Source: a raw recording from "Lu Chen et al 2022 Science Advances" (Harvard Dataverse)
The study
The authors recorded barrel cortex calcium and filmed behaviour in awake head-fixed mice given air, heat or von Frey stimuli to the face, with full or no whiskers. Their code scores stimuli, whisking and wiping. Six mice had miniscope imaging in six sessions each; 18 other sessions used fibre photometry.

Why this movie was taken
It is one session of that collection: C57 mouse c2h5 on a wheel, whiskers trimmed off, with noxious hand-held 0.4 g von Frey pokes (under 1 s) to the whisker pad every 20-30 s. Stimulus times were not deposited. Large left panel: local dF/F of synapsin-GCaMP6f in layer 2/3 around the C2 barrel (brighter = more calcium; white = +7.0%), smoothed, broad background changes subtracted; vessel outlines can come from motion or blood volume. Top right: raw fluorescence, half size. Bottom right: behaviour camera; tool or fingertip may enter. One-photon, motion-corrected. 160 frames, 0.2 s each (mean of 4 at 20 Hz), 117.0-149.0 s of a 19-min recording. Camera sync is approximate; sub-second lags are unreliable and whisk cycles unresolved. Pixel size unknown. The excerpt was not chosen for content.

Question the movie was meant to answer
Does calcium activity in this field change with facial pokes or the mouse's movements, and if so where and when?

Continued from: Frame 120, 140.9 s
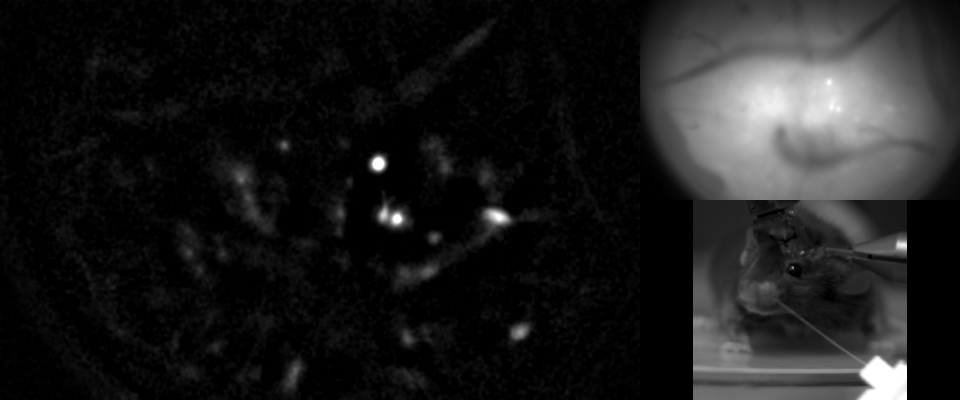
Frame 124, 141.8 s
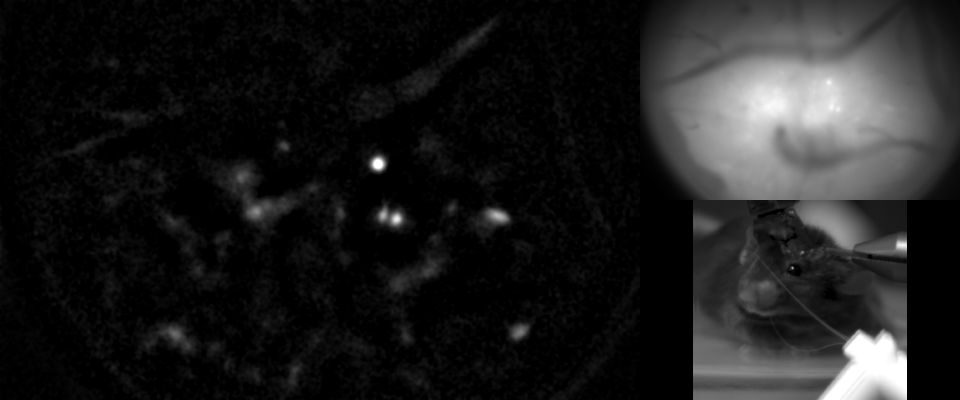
The filament now clearly loads the whisker pad, but the layer 2/3 network answers, so far, with only a small local change. The filament is nearly straight until 141.4 s, then buckles into a deep bow at 141.6 s. By 141.8 s the averaged image holds both a bowed position under the mouth and a nearly straight one across the snout, so it probably slipped and sprang free. This is the clearest forceful contact yet, enough to recruit touch receptors and perhaps nociceptors.

The two strongest cells stay bright throughout. The outer cell that rose at 140.9 s stays high until about 141.4 s, then dims as the load arrives, so force did not start its activity. Across the field, a source brightens at 141.6 s and becomes a branched patch by 141.8 s, when a lower patch joins it. Their timing fits a poke response, but the paws and trunk were already moving, and strengthening vessel outlines make brain motion or blood volume possible contributors. No wiping is visible yet.

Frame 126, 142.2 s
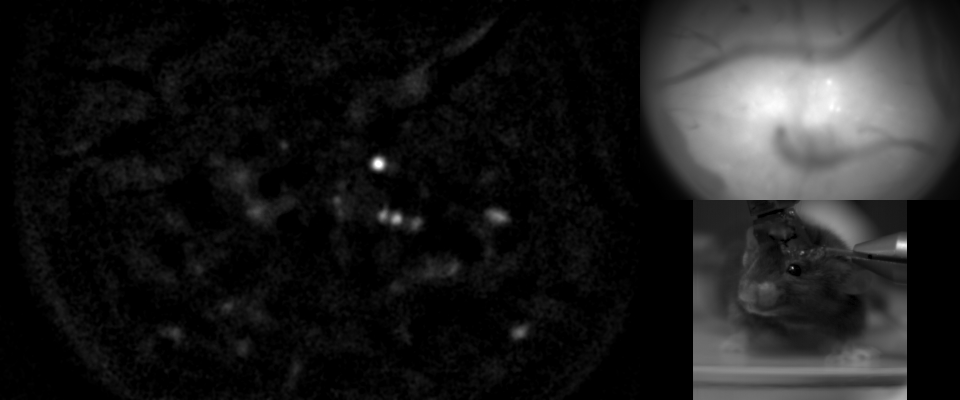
The layer 2/3 tissue now brightens across the whole field as the poke ends, although few individual cells join. The filament lies nearly straight across the snout at 142.0 s as the hand draws back, and it has left the face by 142.2 s. Raw fluorescence, flat until 141.8 s, rises first on the side of the strongest cell at 142.0 s and then everywhere, by about 4% at 142.2 s. Local dF/F hides most of this shared signal, which is probably neuropil and out-of-focus cells. As with the first poke, it begins a few tenths of a second after visible loading.

Among compact sources, the branched patch across the field dims over these 0.4 s, and the lower patch with it. A diffuse patch below the central cells strengthens at 142.0 s, then shrinks. One cell beside the bright pair below the strongest cell is faint at 142.0 s and distinct by 142.2 s. The strongest cell stays bright.

Delayed touch or release input fits the shared rise, but the trunk is swinging behind the fixed head with paws blurred, so a movement or arousal contribution is possible. Vessel outlines turn dark at 142.2 s, as they would when tissue around them brightens; the field does not shift sideways, though blood volume or axial motion may add. The mouse may be withdrawing, but no forepaw reaches the face.

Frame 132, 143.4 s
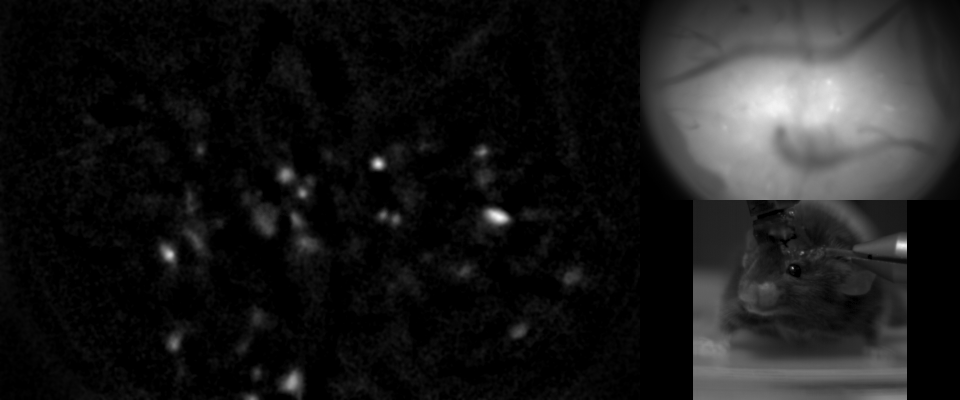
The layer 2/3 tissue lets its shared rise decay, and the network then builds a broad set of active compact cells, about a second later and while the mouse runs. Raw fluorescence stays high across the field until 142.4 s and is back to baseline by 143.0 s, a fast decay like the one after the first poke. Two lower cells brighten by 142.4 s, during the shared rise and soon after the filament leaves. A hazy group across the field strengthens by 142.8 s, and by 143.0 s it resolves into several compact cells as others switch on farther out and at the lower edge. The cell added beside the bright pair fades by about 142.8 s. At 143.4 s the outer cell that had risen at 140.5-140.9 s and then decayed flares again to strong signal, while the long-active strongest cell keeps dimming.

The shared rise is a plausible poke response, but stepwise recruitment a second or more after loading fits direct touch drive poorly. The paws stride and the trunk swings round late, as in the unpoked rises at 130.7 and 135.9 s, so locomotor or arousal input is likelier for these cells. The poke may have intensified running or arousal, an indirect route, although the paws moved beforehand. Vessel outlines fade as cells brighten, favouring neuronal calcium. No wiping is visible.

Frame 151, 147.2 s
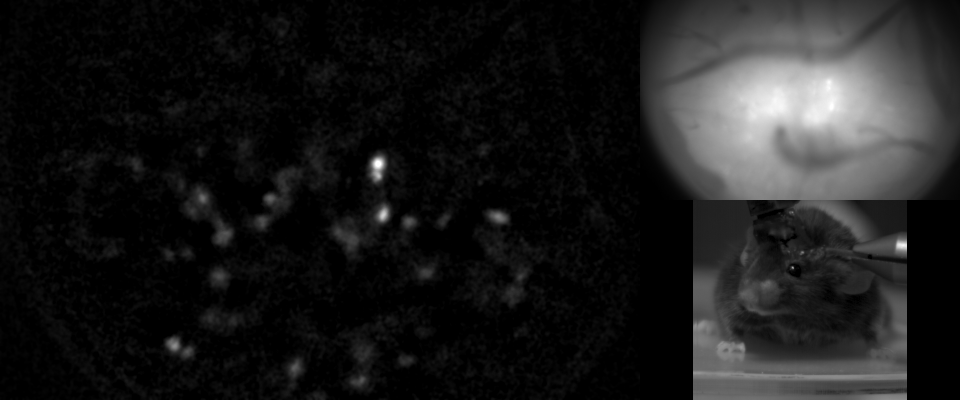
The layer 2/3 network lets its post-running rise decay as the mouse settles, then recruits a new group of cells with no poke, just after a few small steps. The outer cell that flared at 143.4 s saturates the display past 144.6 s, then fades slowly but stays visible at 147.2 s, suggesting sustained firing that tapers off. Other sources join late: a lower cell peaks at 145.0 s and a compact cell with a haze across the field at 145.4 s. By 146.0 s most are dim, as expected when firing falls and GCaMP6f decays.

The mouse mostly stands, but it nudges the wheel at 144.6-144.8 s and again between 145.6 and 146.2 s. From 146.4 s the formerly strongest cell, which had nearly faded, climbs again with its touching neighbour; both are near saturation by 146.8 s, and the cell below them and more scattered cells follow by 147.2 s. This onset comes within a few tenths of a second of the last step, so movement or arousal is a plausible trigger, although the activity continues through stillness; local recurrent activity or unseen whisker-pad movement could also drive it. It shows again that groups of compact cells form without a poke.

A vessel darkens at 144.6-145.2 s, perhaps a delayed blood-volume change after running, but fades before the new cells brighten. No wiping is visible.

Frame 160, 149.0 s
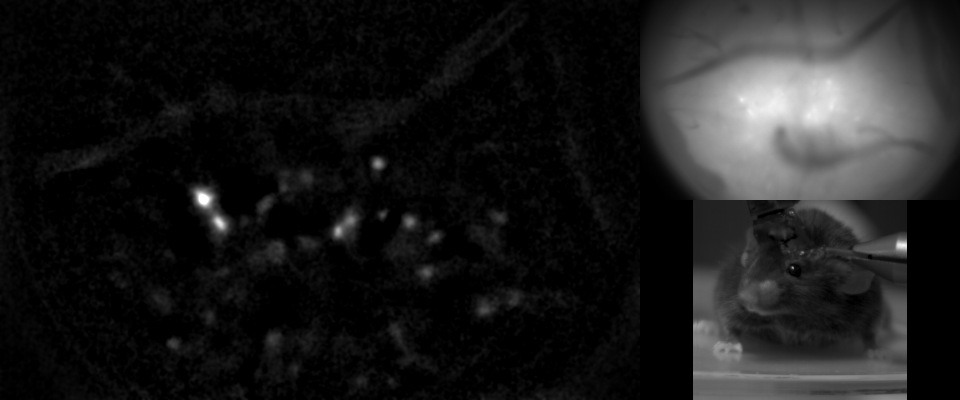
The layer 2/3 network keeps passing strong activity between small groups of cells while the mouse stands still and untouched. A cell in the central haze brightens by 147.6 s and saturates the display at 147.8-148.0 s. As it declines, its neighbour emerges, highest near 148.4 s. Across the field, one cell gives a moderate transient at 147.4-147.8 s, fades, then with its neighbour brightens steeply from 148.6 s; they become the strongest sources at 149.0 s, probably through bursts of spikes. The brighter one is the cell that was strongest at 118.8 s. They also appear as compact spots in raw fluorescence. Meanwhile the earlier strongest cell fades and its partner almost disappears.

The planted forepaw blurs only slightly from 148.8 s, after the pair starts to rise, so local recurrent activity, arousal or unseen whisker-pad movement are likelier drivers. Vessel outlines strengthen during stillness, suggesting blood-volume change or brain drift, but hardly explain these separate cells.

Overall, individual cells show no consistent poke response in this excerpt; groups of them formed during running, after small steps and at rest. The tissue as a whole does show a candidate: its two largest rises in raw fluorescence followed the two visible filament loads. Two events during movement cannot separate touch or pain from startle, so many more timed pokes would be needed.

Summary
Trigeminal input from the whisker pad reaches barrel cortex through brainstem and thalamus, where layer 2/3 neurons combine it with movement and arousal signals. GCaMP6f reports the resulting spiking as slowly fading calcium. Throughout, small changing sets of neurons were active. A filament touched the pad from about 121.2 s, bowed at 122.2 s and left by 122.6 s, when the mouse was running. Raw fluorescence then rose across the whole field, by nearly 10% at 122.8 s, and decayed within a second; scattered cells followed one another until 124.6 s. Without any poke, compact cells rose together at 126.9-127.3 s, just after a small step, and at 130.7 and 135.9-136.9 s with running. One central cell saturated the display from 132.5 s, through two seconds of stillness, and stayed strong until about 144 s. A second filament approached at 138.9 s, after running resumed, reached the pad by 140.3 s and bowed deeply at 141.6 s. Field-wide fluorescence rose again, by 4-5% at 142.2-142.4 s, and many compact cells joined by 143.4 s during running. After a decay, new groups formed from 146.4 s, just after small steps, and at 147.4-149.0 s in stillness. No wiping was visible.

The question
Partly, and differently for tissue and cells. Field-wide raw fluorescence changed after both visible loads, peaking 0.6-0.8 s later: about 9% the first time, strongest in a lower and then a central patch, and 4-5% the second, starting beside the persistent central cell. Elsewhere the same measure never exceeded about 3%, including after eight movement onsets without loading (at most 2.6%). The field did not shift sideways, and the hand had left by the peaks, so stray light or lateral motion is unlikely; neuropil and out-of-focus calcium fits best. Local dF/F hides most of it. Touch, pain, startle and boosted movement cannot be separated with two pokes, and axial motion or blood volume is not excluded. In one other trimmed-whisker session (mouse c2h4), both loads were also followed by large field-wide rises; other sessions were weaker or inconsistent.

Individual cells are not securely tied to pokes. Candidates are a lower cell at 122.6 s, an outer cell from 140.5 s, and cells at 142.2-142.4 s. Compact groups also formed with running or trunk turns (130.7, 135.9-136.9, 138.9, 143.4 s), after small steps (127.3, 146.6 s) and in true stillness (133.5-134.7, 147.4-148.8 s), so movement is correlated but not required.

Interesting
1. The shared rises were brief and spatially uneven. They could be sensory neuropil activity or an arousal volley. I am confident they occurred, moderately that they are neuronal, and less that the poke caused them. A calcium-insensitive channel, logged poke times and sham approaches could test it.

2. One central cell stayed active from about 132.1 to 144 s, through rest, running and the poke, then returned at 146.4 s; its touching neighbour fired only intermittently. It could be an interneuron or an unusually active pyramidal cell; a calcium-overloaded cell is less likely because it fades and recovers. I am confident of the persistence, not the identity. Cell-type-specific labelling and targeted recording would help.

3. Close neighbours often took turns (123.6-124.6, 127.9-130.1, 147.8-148.4 s). This could mean local excitation followed by inhibition or adaptation, or merely chance. Two-photon imaging, shuffled-time tests and single-cell optogenetic stimulation could test it.

4. Running-associated rises often peaked late, near trunk turns. In other work about a third of layer 2/3 neurons increase activity at running onset, lasting seconds (PMC6565743). Postural or accumulated arousal signals could add. Confidence is low to moderate; wheel encoding, pupil and whisker-pad tracking, and regression across the whole session could separate them.

